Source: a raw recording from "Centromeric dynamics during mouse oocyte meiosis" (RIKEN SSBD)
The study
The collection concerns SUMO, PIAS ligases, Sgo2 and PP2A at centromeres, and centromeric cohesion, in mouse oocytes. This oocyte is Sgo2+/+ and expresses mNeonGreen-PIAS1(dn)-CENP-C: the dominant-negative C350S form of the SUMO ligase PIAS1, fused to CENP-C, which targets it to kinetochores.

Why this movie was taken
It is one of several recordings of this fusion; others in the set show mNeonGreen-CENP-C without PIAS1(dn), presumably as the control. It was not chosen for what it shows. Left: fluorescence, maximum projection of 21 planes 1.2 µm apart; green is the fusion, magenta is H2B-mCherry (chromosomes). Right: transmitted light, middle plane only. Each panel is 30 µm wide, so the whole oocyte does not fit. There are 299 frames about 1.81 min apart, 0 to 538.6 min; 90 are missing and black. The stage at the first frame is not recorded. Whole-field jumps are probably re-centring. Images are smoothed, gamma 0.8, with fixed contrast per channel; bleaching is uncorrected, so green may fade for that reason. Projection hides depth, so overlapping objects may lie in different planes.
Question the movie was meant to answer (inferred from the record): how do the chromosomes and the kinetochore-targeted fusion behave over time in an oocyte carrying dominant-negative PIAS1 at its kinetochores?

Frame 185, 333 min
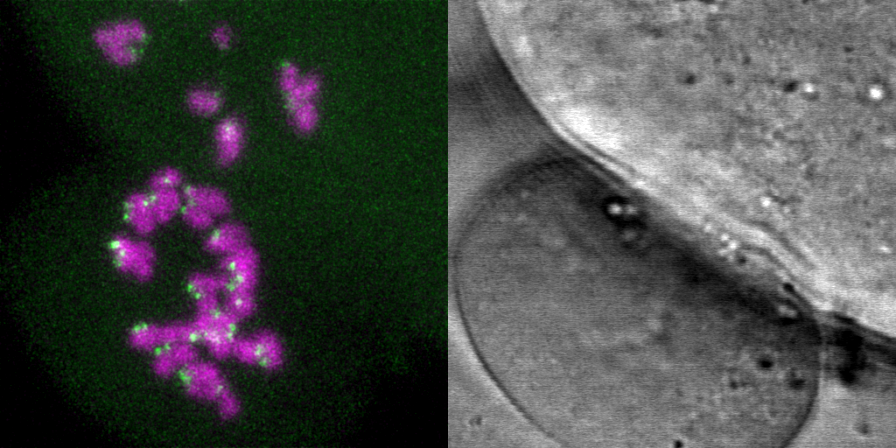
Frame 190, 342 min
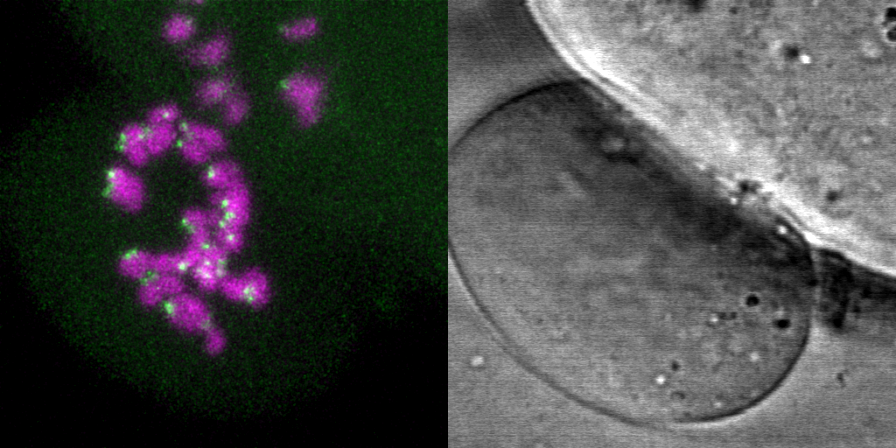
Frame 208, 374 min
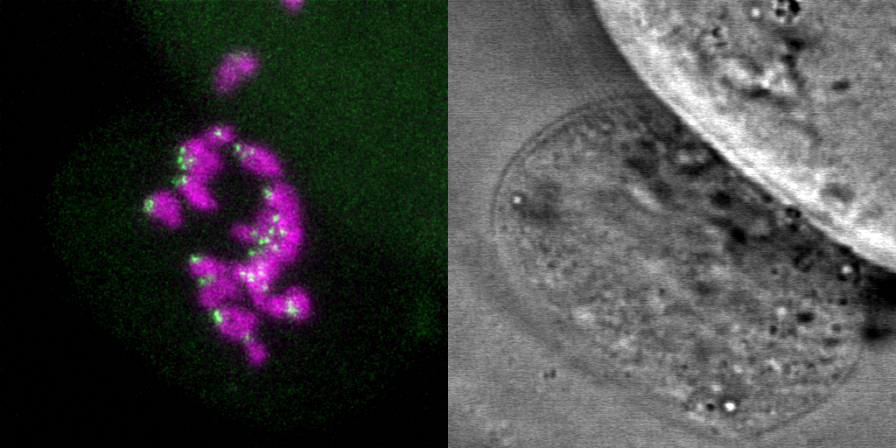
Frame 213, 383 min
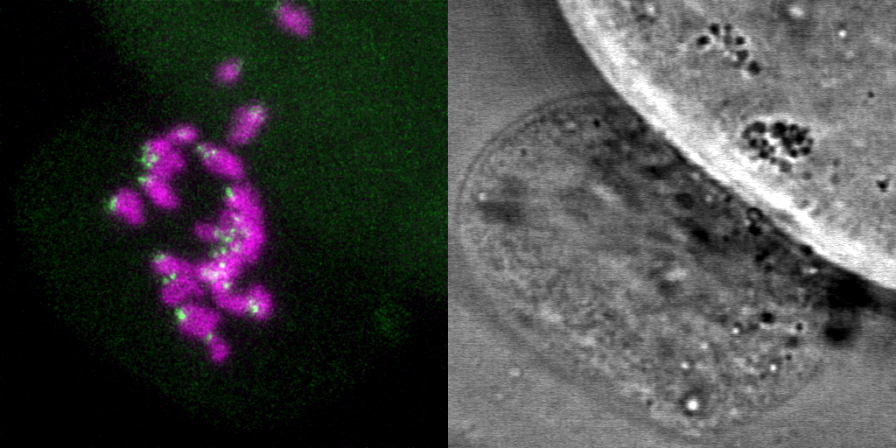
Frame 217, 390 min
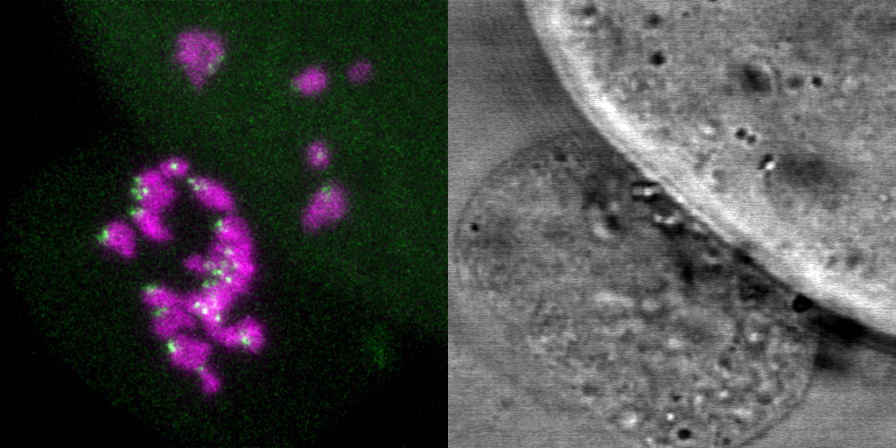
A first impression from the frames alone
The oocyte's visible chromosomes stay unaligned and mobile for hours after a completed anaphase I. Seen: from about 320 to 539 min several separate H2B bodies shift, meet and part under the cortex with no lasting plate, about 8 h after anaphase I. Known: normal mouse oocytes usually hold a compact metaphase II plate by then. Inference: with dead PIAS1 at kinetochores, metaphase II attachment or cohesion may fail although anaphase I succeeds, so kinetochore SUMO ligation might matter more after the first division. Only part of the set is in view, and one movie cannot assign cause.

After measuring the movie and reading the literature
Chromosomes scatter after meiosis I, probably as split sisters
In two of two mouse eggs whose full later course could be followed, and in the partial view of a third, a disabled SUMO enzyme at the kinetochores was accompanied by chromosomes that drifted for hours after the first meiotic division, many of them probably split into single chromatids, as the apparent source study already reports.

Limits first. These movies carry no tubulin or cohesin label, and no active PIAS1 fusion is offered, so neither cause nor mechanism can be tested. The count that would prove sister separation, more than 20 bodies in one oocyte, was never reached: at most 18 in L3 and 20 in L5.

The observation itself stands. In L8, homologues part at about 43-49 min. From 4.5 to 8.2 h later, oocyte chromosomes move a median 0.93 µm per frame relative to the polar-body chromosomes, against 0.04 µm for a polar-body chromosome. With a median of three bodies in view, L8 cannot show that the whole oocyte lacks a plate.

The sister movies show more. Dispersal begins about 80-95 min after anaphase I in all three PIAS1(dn) oocytes that could be followed. That is not abnormal: both controls also loosen. The difference is what follows. In control CENP-C L3 one mass holds over 90% of visible chromatin in 30 of 30 late frames. In PIAS1(dn) L3 and L5 it never does, in 0 of 146 and 0 of 134 frames over six hours or more. The other control ends too soon, so this rests on two oocytes against one, recorded on different days.

Mouse chromosomes are telocentric: a lone chromatid should show one terminal kinetochore dot, a dyad two. One-dot bodies are 471/591 in L3 and 343/479 in L5, against 6/28 in the control. The control is brighter, so I added noise until its signal matched; it then gave 0.29-0.34, against 0.80 and 0.72. The gap narrows but remains. L8 is weaker: 3/13 at frames 72-80 and 73/159 late, against about 0.29 matched. Projection can merge dots or bodies in either direction, and bodies recur between frames.

The best reading is sister cohesion lost between the divisions, leaving chromatids that cannot bi-orient. I put this at about 78%. An attachment defect with sisters still joined is the main rival. The first reader's 'attachment or cohesion' is therefore narrowed towards cohesion, not settled.

It is not new. The recordings appear to belong to Ding et al. 2018, whose title gives this conclusion; I could not open it. The nearest paper I opened, PMC12436617, credits it with showing that PIAS maintains pericentromeric cohesin after anaphase I. Scattering of separated chromatids in mouse eggs is also in print (PMC9858517). Only the long duration might be unreported.

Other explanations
1. Attachment or spindle defect with sisters still joined (about 12%). For: no more than 20 bodies are ever resolved; 86/159 late dotted L8 bodies have two or more dots; 28% of dotted bodies in L5. Against: one-dot fractions in L3 and L5 exceed the signal-matched control; L5 frames 184-192 form an ordered parallel array, suggesting a spindle.
2. A plate outside the field with stragglers in view (about 10% for L8; about 3% for L3 and L5, which show much more of the set). For L8, a median of 3 bodies seen cannot exclude it. Against: the L8 set was already widely scattered at 137-168 min.
3. Photodamage or poor health as the main cause (about 5%). For: the L8 first polar body turns granular between 352 and 374 min; PIAS1(dn) and control were recorded on different days. Against: scatter precedes that by more than 3 h and starts at a similar interval in 3 of 3 oocytes.
4. Ordinary prometaphase II (under 2%). Explains the initial loosening, seen in 2 of 2 controls, but not 6 h or more without regathering.
5. Imaging artefact. Stage drift is excluded for motion. Maximum projection cannot create separation between bodies, but it hides depth, merges bodies, can put two sister dots on one spot, and can make side-by-side chromatids look like a dyad. Dim dots bias towards one: simulated noise does this, but not enough at the measured signal.

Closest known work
Nearest paper opened: PMC12436617 (passages read). Same: states that PIAS/SUMO maintains pericentromeric cohesin after anaphase I, and itself finds single chromatids when cohesion is lost at the transition. Differs: its own experiments use separase that escapes inhibition.
PMC9858517 (passages read). Same: separated chromatids scatter and move in mouse metaphase II eggs after Rec8 removal. Differs: acute Rec8 loss, 3 h imaging; under partial Rec8 loss most chromatids stay near the equator and 62% of misaligned ones return.
PMC5612927 (passages read). Same: single sisters in metaphase II. Differs: Mps1 inhibition, with Sgo2 mislocalised.
Ding et al. 2018 (not opened, no PMC text found): apparent source, same perturbation.
PMC5222697 (abstract only): PIAS in worm oocyte congression at meiosis I; different step.
PMC11496499 (word search only, no match for PIAS or cohesion): SUMO-site mutant Aurora-B disturbs alignment.
Left as new: at most the 6 h or longer duration of the scatter, which may be in the source.

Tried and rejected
Dispersal alone as the phenotype: both controls also loosen. Cloud extent as a plate measure: cut by the field and contaminated by polar-body pieces, replaced by the connected-mass test. Raw one-dot comparison: control brighter, replaced by the noise-matched one. Early anaphase dyads of L3 and L5 as in-oocyte detector controls: too few isolated bodies (4 and 3 dotted; one-dot 0.25 and 0.33). Count above 20 bodies: not reached. Higher segmentation thresholds for L8: polar-body fragments contaminate. Body area as chromatid/dyad classifier: distributions overlap. L6 PIAS1(dn): follows the polar body.

